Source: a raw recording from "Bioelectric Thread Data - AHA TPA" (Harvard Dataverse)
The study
The authors make bioelectric threads, fibrin threads seeded with human iPSC-derived cardiomyocytes (WTC-GCaMP6f line), meant to carry excitation between pieces of heart tissue, and test them by optical mapping.

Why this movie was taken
It is one of repeated, non-independent trials on a single preparation at day 2 of coupling: two linear engineered heart tissues (upright bars) bridged by a thread (crossbar). Here the mould was rotated and the tissue not paced in earlier trials is stimulated, inferred to be now at left. The recorded trigger gives 4 pulses, at about 0.29, 2.29, 4.29 and 6.29 s (0.5 Hz); a pulse does not imply a response. Left panel: raw fluorescence of the voltage dye di-4-ANEPPS. Right panel: -dF/F, 0-5%, black-purple-orange-pale yellow, where bright means depolarised. There are 409 frames of 20 ms, each averaged from 1 ms frames, 0-8.18 s, the whole recording; faster timing is lost. Change is against a running 2 s baseline, lightly smoothed and damped in dim areas. Motion is not corrected, so flicker at edges can be movement, and glow beside tissue can be scattered light. Use of a contraction blocker is not recorded; scale unknown. Several trials share this caption.

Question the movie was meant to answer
When one tissue is paced, do that tissue, the thread and the other tissue show voltage changes, and when and where relative to each pulse?

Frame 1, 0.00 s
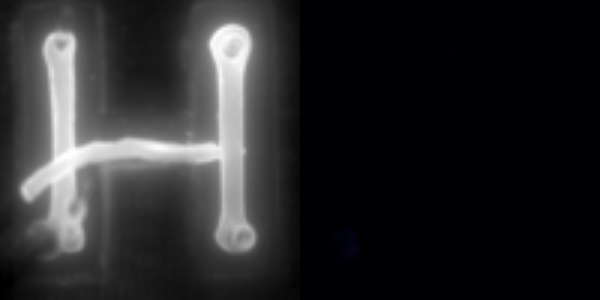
Two bars of engineered heart muscle, each anchored around a post at either end, are bridged by a fibrin thread seeded with cardiomyocytes derived from human iPSCs. The thread lies across the left tissue, its free end extending beyond it, and meets the right tissue near mid-length. In cardiac muscle generally, a stimulus that brings cells to threshold opens sodium channels, and current passing through gap junctions excites the next cells; calcium current then sustains the plateau until potassium currents repolarise them. For the thread to relay a beat, its own cells must be excitable, joined to one another, and electrically coupled at both contacts. Two days may be short for building those junctions, and touching alone does not prove coupling. Pacing the tissue inferred to be at left tests whether excitation crosses thread and both contacts in that direction.

For now the preparation appears electrically quiet: di-4-ANEPPS stains both tissues and the thread, but none shows depolarisation above its baseline, as expected about 0.3 s before the first pulse. The trace of signal at the lower end of the left tissue is too weak to call activity. Staining shows where dye-binding material lies, not that its cells are excitable.

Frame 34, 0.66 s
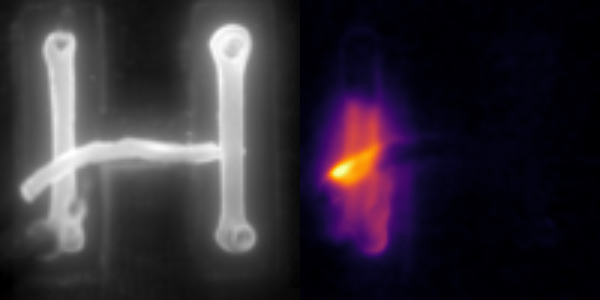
The left tissue is now firing an action potential, and the wave is still travelling. No response is evident at 0.32 s, just after the pulse. By 0.44 s muscle just above its lower post has depolarised, next to a blurred object that is probably the stimulating electrode, since an unpaced recording of this preparation lacks it. By 0.56 s excitation has spread down to the lower post and up toward the thread. By 0.66 s it has passed the crossing, leaving the upper part near rest. Such stepwise spread fits cell-to-cell conduction through gap junctions. The front runs about as fast above the crossing as below it, so the muscle probably conducts similarly on both sides. The timing suggests capture, but one beat cannot exclude spontaneous firing.

The thread segment over the left tissue gives the strongest signal, brightest toward its free arm. Its cells are probably depolarising, though displacement at the thread's edge could add to this. The bridging span shows only faint signal beside the left tissue, and the right tissue remains quiet, so transmission is not yet shown.

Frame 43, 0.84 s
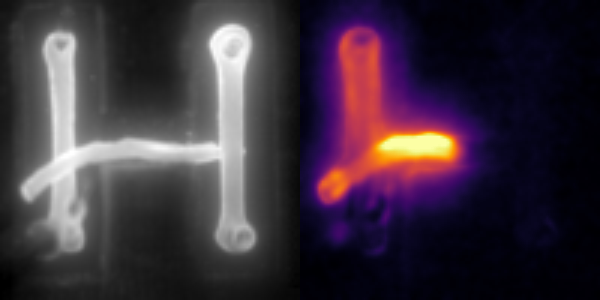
The thread is now carrying an action potential across the gap. From its crossing over the left tissue, excitation has run both ways: out to the free tip, and along the bridge at a steady pace to somewhat past halfway by 0.84 s. This advancing front is hard to explain by movement or scattered light, which strengthens the earlier reading that the thread's cells depolarise. They are evidently joined to one another, and probably received the beat from the left tissue through gap junctions at the crossing. The thread's larger signal need not mean a larger voltage swing, since dye binding and background differ.

In the left tissue, the wave has reached the upper post, travelling about as fast as in the thread. The lower end, first to fire, has largely repolarised, and the thread over the tissue is fading, so recovery follows activation order. The right tissue remains quiet, as expected while the front is still short of it.

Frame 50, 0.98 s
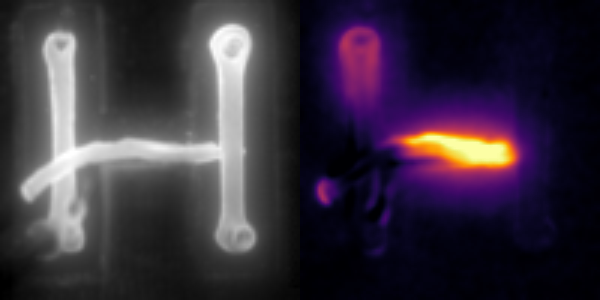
The thread has carried the beat across the gap: its wavefront advances through every frame and by 0.98 s reaches the near edge of the right tissue. The thread's cells are therefore excitable and joined along the whole bridge. The right tissue is still at rest, which does not yet mean block, since the front has only just arrived. In cardiac tissue generally, a thin strand can excite a larger mass late or not at all, because the resting cells drain its current.

Behind the front, potassium currents are probably restoring rest. The left tissue recovers from the crossing toward the upper post, and the free arm from the crossing toward its tip, both following activation order. The bridge's depolarised stretch has been lengthening because the front ran most of the span before cells beside the left tissue began to recover. Those cells stay depolarised for about 0.25 s at half height, no longer than the thread at the crossing and slightly less than the left muscle at about 0.3 s, so the bridge need not have longer action potentials. Its upper edge outlasting its lower, and dark streaks at the crossing, suggest contraction also contributes.

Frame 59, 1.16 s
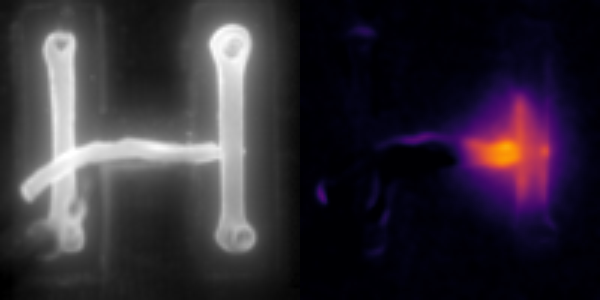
The right tissue is now firing: the beat has crossed the thread's second contact and is spreading both ways along the muscle. The wavefront, steady along the bridge, reaches the near edge at about 0.99 s. The tissue answers after only a short wait, roughly 0.06 s: signal appears inside it from about 1.06 s and runs up and down from the junction by 1.16 s, while both posts stay quiet. It grows while the thread fades, so light scattered from the thread cannot explain it. The wait may reflect the resting muscle draining the thread's current, sparse gap junctions, or simply conduction along a stretch of thread hidden by the tissue.

A spot on the tissue's far edge, level with the thread, lights early, where a small stub protrudes. The thread may therefore pass beneath the tissue. Stronger signal along the edges could include movement.

Behind, the left tissue has almost recovered, and the bridge repolarises toward the right. Its lingering upper rim, paired with a dark lower side, fits displacement better than lasting depolarisation.

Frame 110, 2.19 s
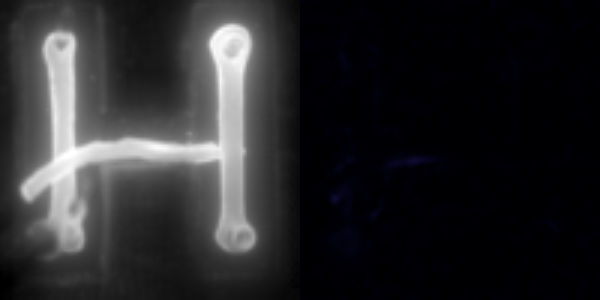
The preparation has completed one relayed beat and is electrically quiet again, about 0.1 s before the second pulse. Excitation swept the right tissue from the thread junction: by 1.32 s it filled the shaft and the nearer, lower post, and was only starting in the farther, upper post. The whole tissue was therefore recruited, not just a patch at the contact.

Recovery kept the same order. The junction was already dimming at 1.32 s, the mid-shaft was nearly at rest by 1.50 s while both posts, especially the upper, stayed depolarised, and only faint rims remained at 1.68 s.

The thread's end recovered while the right tissue was still depolarised, yet no wave returned along it. Its cells were probably still refractory, as inactivated sodium channels need time at rest to reopen.

No spontaneous beat appears in the remaining half second. That is weak evidence for capture, because in unpaced recordings this preparation beats on its own, usually every one to three and a half seconds; the coming pulse is the better test. Weak streaks on the thread and lower left tissue do not spread, so they are not activity.

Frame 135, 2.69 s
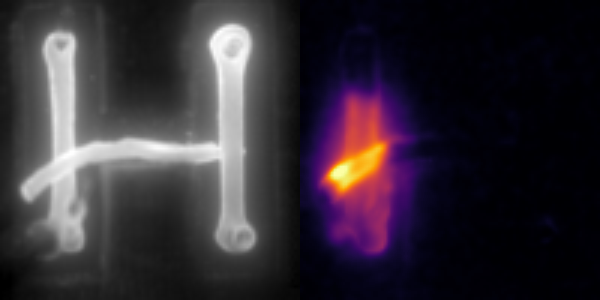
The second pulse has started another beat in the left tissue, and the delay repeats. Its cells are still quiet at 2.35 s, depolarised just above the lower post by 2.45 s, about 0.16 s after the pulse, and the wave is well above the crossing by 2.69 s. The same site firing at a similar delay makes capture much more likely than a spontaneous rhythm. Nothing in the movie shows what fills the lag; slow, near-threshold excitation beside the electrode is one possibility.

This beat also shows who leads at the crossing. At 2.61 s muscle on both sides of the thread has fired, while most of the overlying thread remains dim, lit mainly along its upper edge; by 2.69 s it gives the strongest signal. Judging from the front on either side, the muscle hidden under the thread fires about 0.25 s after the pulse and the thread nearly 0.1 s later. The thread is therefore activated after the tissue, as expected if gap-junction current from the muscle excites it, rather than the pulse directly.

The bridge and right tissue have not yet fired. A faint rim beside a dark streak near the crossing is probably movement.

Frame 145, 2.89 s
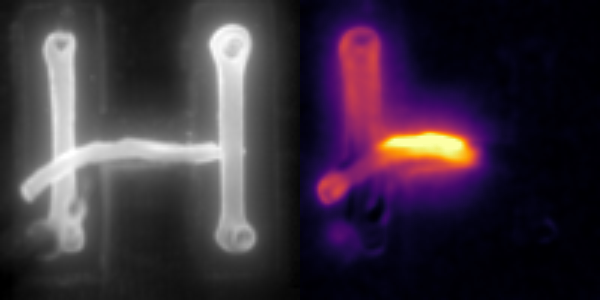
The thread is relaying the second beat along the same path at almost the same time: about 0.56 s after each pulse the front is just past mid-bridge and the left tissue's upper post has fired. This repeatability argues that each pulse triggers the wave and that the thread's electrical connections are stable from beat to beat. Excitation spreads from the crossing to the free tip and steadily along the bridge, reaching about two-thirds of the way by 2.89 s. The similar speed of the front in the left tissue suggests the thread conducts about as well as the muscle.

Recovery again trails activation. The lower left tissue fades first, then the crossing, while the upper post, free tip and bridge remain depolarised. Dark patches in the lower tissue, and the thin rim and dark streak ahead of the bridge front before it arrives, fit contraction tugging on the thread. The right tissue is still at rest, as expected before the front arrives.

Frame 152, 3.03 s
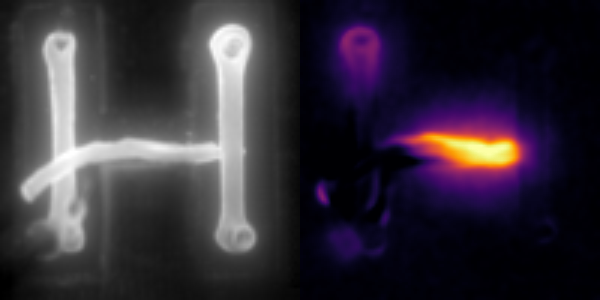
The thread has brought the second beat to its far contact. The front runs along the last third of the bridge at nearly the same pace, only slightly slower near the end, and reaches the right tissue's edge at about 3.00 s, 0.71 s after the pulse. The first beat arrived at a similar delay. By 3.03 s it has stood at the edge for only about 0.03 s, too briefly to call a block. Current draining into the larger resting muscle or few gap junctions could hold it, but if the thread dives beneath the tissue, conduction may be continuing hidden from view. The right tissue has not fired, so transmission of this beat is still open.

The thread's end stays strongly depolarised and can keep supplying current, while repolarisation approaches from the left. With the visible front at the thread's end, the depolarised stretch is now shortening. The left tissue has recovered except around its upper post, and the free tip keeps only a thin rim, possibly movement.

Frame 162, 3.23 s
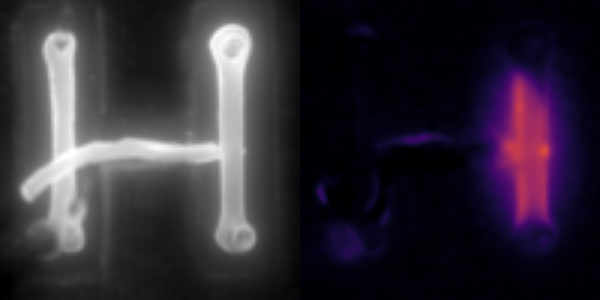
The right tissue has caught the second beat, so the thread's far contact has now transmitted both paced beats. The stub on the tissue's far edge begins to depolarise at about 3.07 s, and muscle beside the contact follows by 3.09 to 3.13 s, roughly 0.8 s after the pulse as before. The wave then runs both ways, reaching the lower post and nearing the upper one by 3.23 s. This spread while the thread fades is conduction through muscle. The stub's response follows the front's arrival by only about 0.06 s in both beats, so the junction is dependable and its delay modest, about what a short hidden stretch of thread could account for.

The stub lights before most of the muscle between it and the thread, strengthening the idea that the thread continues beneath the tissue. Yet toward the upper post the near edge leads the far edge, so the muscle is probably entered mainly on the thread's side.

The bridge repolarises toward the contact, its last stretch fading only after the muscle fires, consistent with sustained current supply. The left tissue's upper post has recovered.

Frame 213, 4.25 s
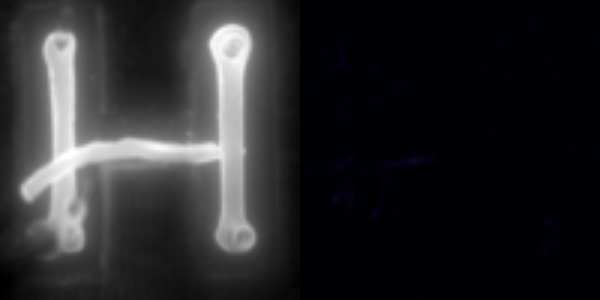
The preparation has finished its second relayed beat and is electrically quiet about 0.04 s before the third pulse. Excitation filled the right tissue out to both posts by 3.41 s, so this beat, like the first, recruited the whole muscle. Repolarisation, probably driven by potassium currents, was already under way near the thread contact. By 3.57 s the shaft was nearly at rest and mainly the posts stayed depolarised, the upper more strongly; by 3.73 s only faint rims remained. Recovery thus again follows activation outward from the contact.

At the contact, the near side dimmed while the far edge was still lit. This fits entry on the thread's side, although the stub's early firing complicates that, and contraction could darken the near edge.

No wave returned along the thread and no spontaneous beat appears in the last half second, as before the second pulse. Since this preparation's own unpaced beats are usually a second or more apart, the silence adds little; the case for capture rests on the repeated delay after each pulse. The weak streaks on the thread and lower left tissue recur without spreading, probably from slow mechanical relaxation or baseline correction.

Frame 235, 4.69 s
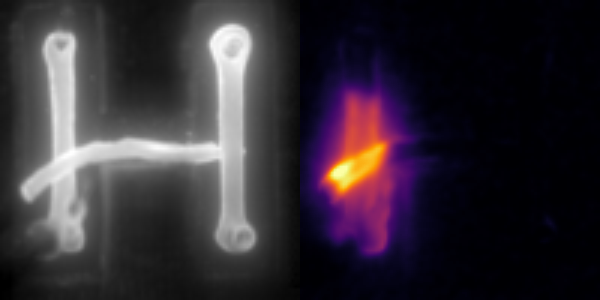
The third pulse has captured the left tissue as the first two did, so three pulses have now produced three beats on nearly the same schedule, which makes a coincident spontaneous rhythm very unlikely. The muscle is quiet at 4.33 s and depolarised between the thread and the lower post by 4.47 s. Excitation reaches that post by 4.55 s, so the beat starts just above it, beside the probable electrode.

The muscle again leads the thread. At 4.61 s it has fired on both sides of the crossing while the overlying thread stays dim; by 4.69 s the thread there is strongly depolarised across the tissue's width. Once started, the thread is recruited across that width within about 0.04 s, which fits many contacts along the crossing. Yet it fires nearly 0.1 s after the muscle probably hidden beneath it, at least as long as the wait at the right tissue in earlier beats. A large muscle should drive a thin strand easily, so few gap junctions or poorly excitable material between the two are possible reasons.

The wave is now partway to the upper post, and signal in the lower muscle is beginning to fade. The bridge and right tissue remain at rest; faint rims ahead are probably movement.

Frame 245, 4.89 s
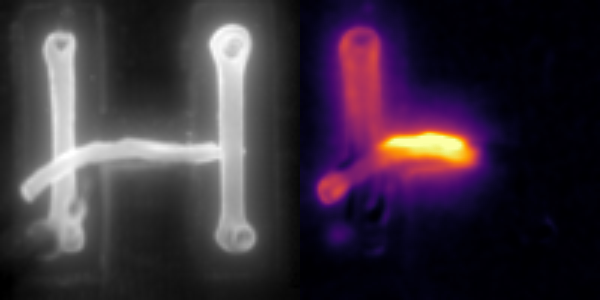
The thread is relaying the third beat on the schedule of the second: 0.6 s after the pulse, the wavefront is again about two-thirds of the way along the bridge. It leaves the left tissue by 4.73 s and then advances steadily, so neither the thread's excitability nor its cell-to-cell coupling has visibly weakened over three beats. The same wave reaches the free tip by about 4.75 s and surrounds the left tissue's upper post by 4.83 s. The right tissue is still at rest, with the front short of its contact.

Recovery starts in the lower left tissue, and the crossing fades by 4.89 s while the adjoining bridge remains strongly depolarised. The bridge there fired about 0.05 s after the crossing and gives a larger signal, and both stay depolarised for about 0.25 s at half height, so the crossing recovers first simply because it fired first. Contraction may sharpen the contrast, as the dark patches in and beside the lower tissue suggest.

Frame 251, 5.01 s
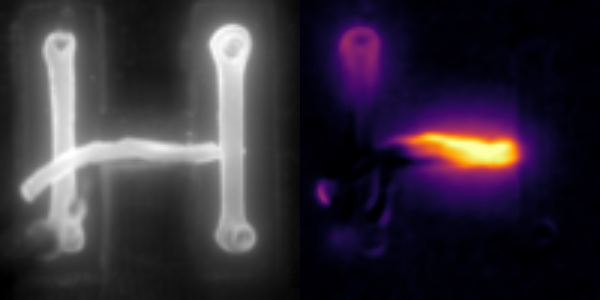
The thread has delivered the third beat to its far contact. The front runs along the last third of the bridge at a nearly even pace, slows only by about a fifth over the final stretch, and reaches the right tissue's near edge by 5.01 s, about 0.7 s after the pulse. Such mild slowing could reflect current lost into coupled resting muscle or fewer connections near the thread's end. The right tissue is still at rest, and the glow around the thread stops sharply at its near edge, so this beat's transmission remains open. The thread's end is strongly depolarised, as needed to keep supplying current to the resting muscle.

Repolarisation is clearing the route behind. The left tissue recovers from the crossing upward until only the upper post and adjoining muscle remain depolarised, and the free tip shrinks to a thin rim. The crossing and the bridge's lower side nearby become darker than the surrounding glow while the upper rim persists. Recovery alone would not do this, so contraction probably contributes to the late darkening there.

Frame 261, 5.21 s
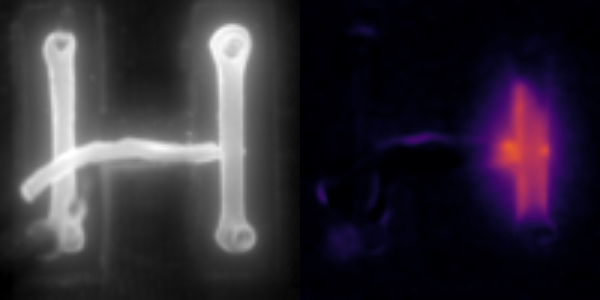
The right tissue has now fired for a third time, so every pulse so far has produced a beat that crossed both contacts. The hold ends as before, about 0.8 s after the pulse: the stub on the far edge depolarises by 5.07 s, and muscle at the near edge by 5.11 s. Excitation then runs both ways along the muscle, nearing the lower post by 5.21 s but still short of the upper. The unchanged delay over three beats argues against progressive fatigue at this junction.

The stub again leads the muscle between, while the near edge leads the far edge toward the upper post. This fits a thread continuing beneath the tissue but exciting it mainly on the near side.

About half the bridge is still depolarised when the muscle fires, so current supply probably outlasts the wait with some margin. Repolarisation then clears the bridge toward the contact, a dark lower side spreading behind it, probably from contraction. The left tissue's upper post has nearly recovered.

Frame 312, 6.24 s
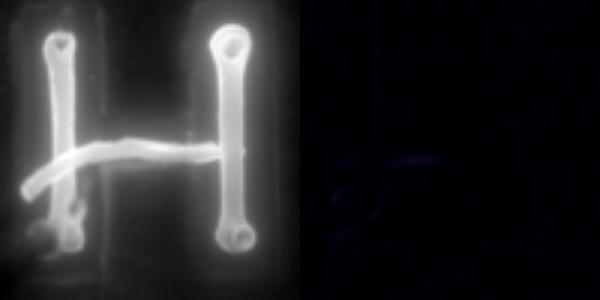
The preparation has completed its third relayed beat and is electrically quiet about 0.05 s before the fourth pulse. The right tissue was again recruited out to both posts, by 5.37 s, while muscle at the thread contact was already repolarising, its near side ahead of its far edge. By 5.55 s the shaft was almost at rest and mainly the posts stayed depolarised, the upper more strongly, as expected since the wave reached it last. Only faint rims remained at 5.73 s. The thread's end had recovered by 5.37 s, yet the still-depolarised muscle sent no wave back, again probably because the thread was refractory.

No spontaneous beat fills the pause. The tissues are not silent by nature, because in unpaced recordings this preparation beats on its own, usually every one to three and a half seconds. Pacing every 2 s probably keeps that rhythm suppressed or pre-empts it, and the fixed delay after each of three pulses is what shows capture. The bridge's faint streak lay on its upper edge during the beat but now lies on its lower edge. That swap fits the thread shifting as it contracts and relaxes, and strengthens the reading of these rims as movement rather than voltage.

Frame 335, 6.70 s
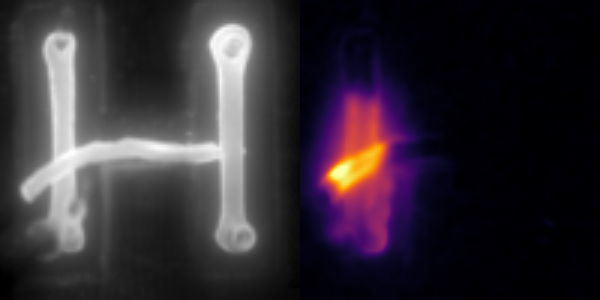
The fourth and last pulse has captured the left tissue, completing a one-to-one response at the driven muscle. Its cells are depolarised between the thread and lower post by 6.46 s, and excitation fills the muscle from the crossing to that post by 6.54 s. A very faint haze beside the lower post is already growing before the pulse and lies over the blurred object that is probably the electrode, so it is unlikely to be cells firing early.

The muscle leads the thread for another beat: at 6.62 s it has fired on both sides of the dim crossing, and by 6.70 s the overlying thread is strongly depolarised. The wave continues toward the upper post.

As the muscle fires, the bridge's faint rim shifts from its lower to its upper edge, with a dark patch beside the lower tissue. Contraction, triggered by calcium release after depolarisation, probably tugs the thread. The bridge and right tissue have not fired yet.

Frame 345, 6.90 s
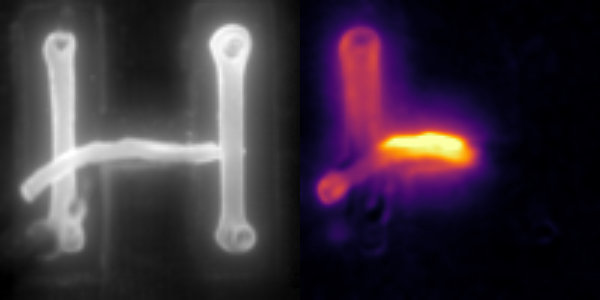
The thread is relaying the fourth beat on the same schedule: 0.61 s after the pulse, the wavefront is about two-thirds of the way across the bridge. Its pace is even from 6.74 to 6.90 s and slightly slower than that of the wave climbing the left tissue, which surrounds the upper post by 6.84 s. Speed in a cardiac strand depends on sodium current and gap-junction coupling, so neither has visibly weakened over four beats. The right tissue is still at rest, with the front short of its contact.

Recovery again starts in the lower muscle. The crossing has faded by 6.90 s, nearly 0.3 s after it fired, while the bridge beyond it, which fired later, is still strongly depolarised. Crossing, free arm and bridge all stay depolarised for about a quarter second at half height, so firing order alone accounts for the sequence and the thread's action potentials appear similar along these parts. Dark patches at the crossing suggest movement also contributes.

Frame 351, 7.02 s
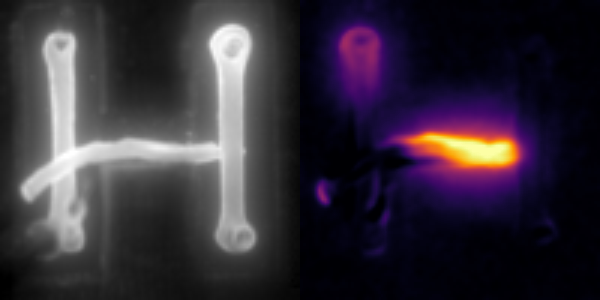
The thread has delivered the fourth beat to its far contact. The front advances evenly, loses about a fifth of its speed over the last stretch, and reaches the right tissue's near edge by 7.02 s, 0.73 s after the pulse. The right tissue is still at rest, so the slight slowing precedes any visible response in it. This fits the load of coupled resting muscle, though fewer cell connections near the thread's end are also possible.

Bridge cells next to the left tissue are fading roughly a quarter second after firing. If cells at the contact stay depolarised as long, they could supply current well beyond the roughly 0.06 s wait of earlier beats. The bridge's lower side darkens ahead of its upper rim, so movement blurs this estimate. The left tissue has recovered up to near its upper post, and the free tip keeps only a thin rim.

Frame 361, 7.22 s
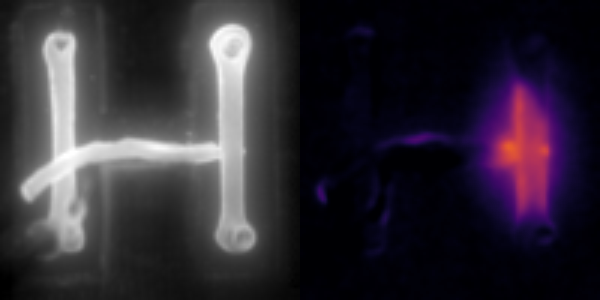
The right tissue has caught the fourth and last beat, so all four pulses have now crossed both contacts. As before, the stub on the far edge depolarises first, by 7.08 s, and muscle at the near edge follows by 7.12 s, about 0.8 s after the pulse. Excitation then runs both ways through the muscle, reaching close to the lower post by 7.22 s but not yet the upper one. The short wait between the thread's arrival and the tissue's response, about 0.06 s, has therefore cost no beats at this pacing rate.

Toward the upper post the near edge leads, whereas toward the lower post the front is nearly level across the tissue. The muscle is probably entered mainly on the near side, with cells around the stub perhaps helping excite the lower far side.

The thread's end is already dimming before the muscle fires but is still strongly depolarised then, leaving some margin. Repolarisation then clears the bridge to a short stretch at the contact, where depolarised muscle may slow the last recovery.

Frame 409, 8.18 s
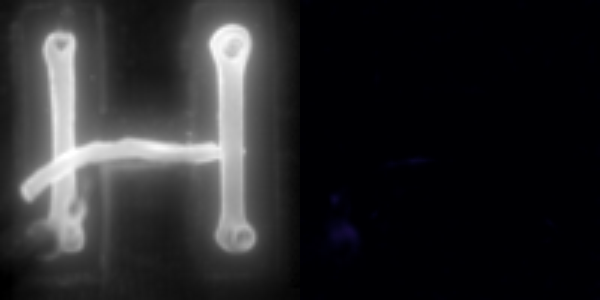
The preparation has completed its fourth relayed beat and returned to rest. By 7.38 s excitation had reached both posts of the right tissue, while muscle at the thread contact was already repolarising, near side first. At 7.54 s mainly the posts stayed depolarised, the upper more strongly, and by 7.86 s the muscle was quiet. No wave returned along the thread.

A weak haze beside the left tissue's lower post grows by 8.18 s with no new pulse. It lies over the probable electrode and does not spread, so baseline correction or movement is likelier than cell activity.

Each of four pulses was thus followed by a beat in the left tissue, thread and right tissue, in that order, with stable delays. Capture rests on this timing, because in unpaced recordings the same preparation beats spontaneously, usually every one to three and a half seconds, at irregular intervals. This direct path strongly supports coupling through the thread, but in one direction, at one slow rate, in one preparation.

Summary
Cardiomyocytes in the two tissues and the thread behave as one excitable path. Action potentials probably pass between cells through gap junctions, and potassium currents then restore rest. The preparation produced four similar beats, one after each pulse. The left tissue depolarised just above its lower post, beside the probable electrode, about 0.15 s after the pulse (by 0.44, 2.45, 4.47 and 6.46 s). Muscle beside the crossing fired before the overlying thread, which was strongly depolarised by about 0.4 s after the pulse. Excitation then ran to the free tip and steadily along the bridge. It reached the right tissue at about 0.7 s (0.98, 3.00, 5.01, 7.02 s), and muscle there responded about 0.06 s later, clearly by 0.8 s (1.08, 3.09, 5.11, 7.12 s). Excitation spread both ways to the posts by roughly 1.1 s. Recovery followed activation, the thread staying depolarised for about a quarter second along its length. No return wave or extra beat appeared, and the preparation was quiet between beats (2.19, 4.25, 6.24, 8.18 s). Moving rims and dark streaks suggest contraction.

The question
The movie answers the question clearly for sequence and timing. After every pulse the left tissue depolarised first, then the thread, then the right tissue, at about 0.15, 0.4 and 0.8 s. The left tissue and crossing are seen at 0.66, 2.69, 4.69 and 6.70 s, the advancing thread front at 0.84, 2.89, 4.89 and 6.90 s, and the right tissue's response at 1.16, 3.23, 5.21 and 7.22 s. Travelling fronts with stable delays are hard to explain by movement or scattered light. Capture is strongly supported by the fixed delay, not by silence between beats: in unpaced recordings this preparation beats on its own, irregularly, usually every one to three and a half seconds. No uncoupled control is shown, and the reverse direction, faster rates and other preparations are not tested in this movie.

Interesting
1. Both contacts add a delay. The thread fires nearly 0.1 s after the muscle estimated to lie beneath it at the crossing, and the right muscle about 0.06 s after the thread reaches its edge. So the large muscle does not excite the thin thread faster than the thread excites the muscle. Sparse gap junctions or material between them may slow the crossing; at the right, drained current or a hidden stretch of thread, suggested by the early far-edge stub, may suffice. The order is clear, the size of the crossing delay is an estimate, and the cause is uncertain. Connexin-43 staining, sectioning through both contacts, and pacing at rising rates would help.

2. The thread conducts at a speed between those of the two tissues: roughly a sixth slower than the left and a quarter faster than the right. The speeds repeat from beat to beat; whether alignment, cell density or sodium current explains the difference is unknown. Compare cell alignment and density, and map each piece alone.

3. The driven tissue responds visibly only after about 0.15 s. Slow, near-threshold excitation beside the electrode or poorly coupled muscle there could explain it. The delay is clear, the explanation tentative. Move the electrode, vary stimulus strength, and map unaveraged 1 ms frames.

